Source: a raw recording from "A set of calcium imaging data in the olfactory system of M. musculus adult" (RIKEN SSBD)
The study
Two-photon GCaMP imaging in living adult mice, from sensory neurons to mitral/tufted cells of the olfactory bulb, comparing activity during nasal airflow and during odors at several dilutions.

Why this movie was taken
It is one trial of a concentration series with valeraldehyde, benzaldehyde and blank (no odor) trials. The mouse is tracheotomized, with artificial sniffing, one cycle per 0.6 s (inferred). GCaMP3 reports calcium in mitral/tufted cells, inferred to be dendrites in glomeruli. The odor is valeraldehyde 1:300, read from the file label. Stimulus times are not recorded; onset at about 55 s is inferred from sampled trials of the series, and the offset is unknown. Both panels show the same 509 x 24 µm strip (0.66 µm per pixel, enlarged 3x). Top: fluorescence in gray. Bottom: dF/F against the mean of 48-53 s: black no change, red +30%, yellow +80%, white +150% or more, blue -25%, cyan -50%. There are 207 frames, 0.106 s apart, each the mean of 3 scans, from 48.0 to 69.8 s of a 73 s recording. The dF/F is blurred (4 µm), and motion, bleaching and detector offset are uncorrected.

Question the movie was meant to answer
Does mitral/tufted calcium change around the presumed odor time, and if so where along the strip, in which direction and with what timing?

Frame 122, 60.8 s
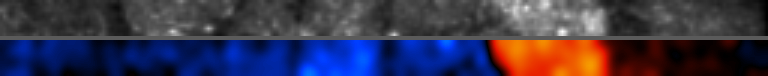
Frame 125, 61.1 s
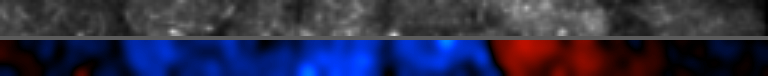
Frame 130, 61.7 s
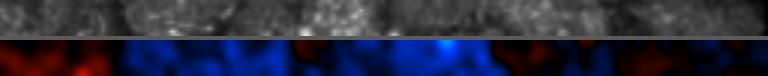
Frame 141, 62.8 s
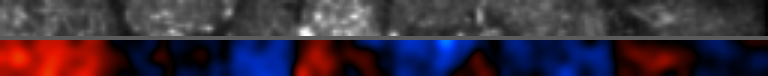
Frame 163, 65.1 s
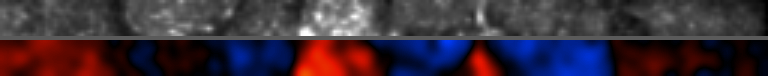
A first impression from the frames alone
Airflow rhythm returns inverted in the two most odor-driven glomeruli, then goes flat. Before odor the broad glomerulus rose with the brightest one, and the first-excited followed about 0.1 s later. According to the frame-by-frame notes, at about 62-66 s both are high when the brightest is low, with shrinking swings, and the blank does not show this. Inference: with their own sensory drive adapted, airflow-locked inhibition from neighbors may be what remains visible. Such inhibition would normally be hidden beneath excitation. The contact sheets sample too sparsely to prove the inversion.

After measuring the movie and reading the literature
Two smell-driven glomeruli briefly follow airflow upside down
In one trial in one mouse, after a strong odor ended, two of seven measured glomeruli in the olfactory bulb kept following the nasal airflow rhythm for about four seconds with peaks and troughs swapped and then went nearly flat; the cause was not tested.

What is not shown comes first. This is one trial in one animal; no second valeraldehyde 1:300 trial was available, 0 of 3 other odor trials repeat the effect, and nothing in the files can test inhibition.

Mitral and tufted dendrites in these glomeruli rise and fall with the artificial sniff even without odor, each glomerulus at its own time in the 0.6 s cycle. The first reader suspected from sparse stills that the two most excited glomeruli came back upside down after odor. Measured frame by frame, they did: 2 of 7 glomeruli.

Before odor the broad glomerulus leads the brightest by 20 degrees and the first-excited one lags it by 48. At 62.6-66.2 s they sit at 162 and -136 degrees from it, in seven of seven cycles. Against its own earlier phase each has moved by 156-180 degrees, while 0 of 75 control windows per glomerulus moved more than 22. Every patch with a significant rhythm agrees, 18 of 18 and 24 of 24. Four other glomeruli stayed within 20 degrees, so the clock did not slip; the seventh was too weak. Motion, gap-signal subtraction and detrending do not produce it, and averaging three scans cannot invert some glomeruli within a frame and spare others. By 66.5-69.8 s the rhythm is flat in one and nearly flat in the other.

The blank and valeraldehyde 1:8100 keep their phase. After benzaldehyde the first-excited glomerulus is flat, but at 1:100 three glomeruli, including the broad one, are shifted by 98-121 degrees, and at 1:300 two others by 56-69. Post-odor phase change is therefore wider than these two glomeruli and may be graded; only the near-180-degree case is peculiar to this trial.

Amplitude tracks how far fluorescence stands above its floor (r 0.93 and 0.98), as suppression of decaying activity would, but decaying antiphase excitation would look the same. The lag between the two glomeruli is roughly kept (69 before, 61 after; 53-71 by method), which points to each channel's own input rather than one shared rhythm. I infer net airflow suppression within each channel at about 35%; neighbors, retained odor acting in the pause, and a changed mitral/tufted mix are about 20% each. A slightly faster rise than fall favors excitation, weakly.

Nearest in print is inhalation-linked suppression of mitral/tufted calcium, seen only when ongoing activity is high (PMC6597857). What remains new is a glomerulus going from normal to inverted to flat. Ten searches did not find it, but the probable source paper, Iwata et al. 2017, could not be opened.

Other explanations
1. Inhibition from neighbors, as the reader proposed (about 20%). For: D oscillates strongly (0.16), opposite to E and F. Against: F's trough (about -73 deg) slightly precedes D's peak (-53 deg), and E and F keep their lag, so D alone is unlikely to be the common source; different neighbor sets could do it.

2. Excitation in the opposite part of the cycle: odor retained in mucosa or tubing acting when flow pauses, or late residual drive (about 20%). For: faster rise than fall, decay over seconds, strong dose, intermediate shifts in Bz 1:100. Against: during odor F is only about 32 deg from baseline phase, and odor-driven E and F in Val 1:8100 are 35-45 deg late, so ordinary odor timing does not reach 180 deg.

3. Changed mix of mitral and tufted dendrites, which peak at different sniff phases (PMC7378796) (about 20%). For: a glomerular average sums both; a changing mix can give graded shifts as well as an inversion. Against: it must give nearly 180 deg in two glomeruli with different starting phases.

4. Artefact of motion, neuropil, clock, averaging or display (about 5%). Against: checks. The 3-scan averaging (0.106 s) samples 5.7 points per cycle and cannot move one glomerulus by half a cycle while others in the same frames stay. The strip averages cells within each glomerulus, so it cannot say which cells invert; the excerpt ends at 69.8 s, so recovery is unseen.

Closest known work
Nearest: PMC6597857 (passages opened): two-photon GCaMP in mitral/tufted cells with artificial inhalation; inhalation-linked suppression, also with clean air, detectable only when ongoing activity is high enough. Same: airflow-locked decreases and their dependence on baseline activity. Differs, and what is left as new: a glomerulus that is airflow-excited before odor, inverted after it and then flat.

PMC7378796 (passages opened): mitral and tufted cells lock to different sniff phases; putative mitral cells shift phase during odor. Differs: no post-odor inversion in the passages read.

PMC8059884 (passages opened): suppressed mitral/tufted calcium is nearly always matched by reduced glutamate, which favors a presynaptic cause. Differs: no inverted airflow rhythm in the passages read.

PMC5179112 (passages opened): respiration-driven inhibition gates sensory responses. Differs: optogenetic input, no after-odor state.

PMC3610170 (passages opened): sniff-locked glomerular calcium, habituation, offset responses. Differs: no inversion in the passages read.

PMC3027679 (passages opened): nasal flow rate reshapes bulbar odor responses; nothing on post-odor phase in the passages read.

PMC4585128 (abstract only): habituation after 30 s odor reflects reduced peripheral input.

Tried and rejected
Clock slip: rejected for this trial. Gradual drift of phase: not supported here. Motion: rejected. Neuropil spill: rejected as main cause. Detrending of F's decay: rejected by planted control. Residual odor at its ordinary phase: rejected. General effect of any strong odor: not supported by benzaldehyde. C, also strongly excited, has too weak a baseline rhythm to test (0.022-0.025). Effect unique to E and F: narrowed, since A and G also change phase after benzaldehyde, without inverting. Juxtaglomerular spot at x 474-486 as the inhibitor: rhythm after odor 0.046 with error 0.013, too uncertain.

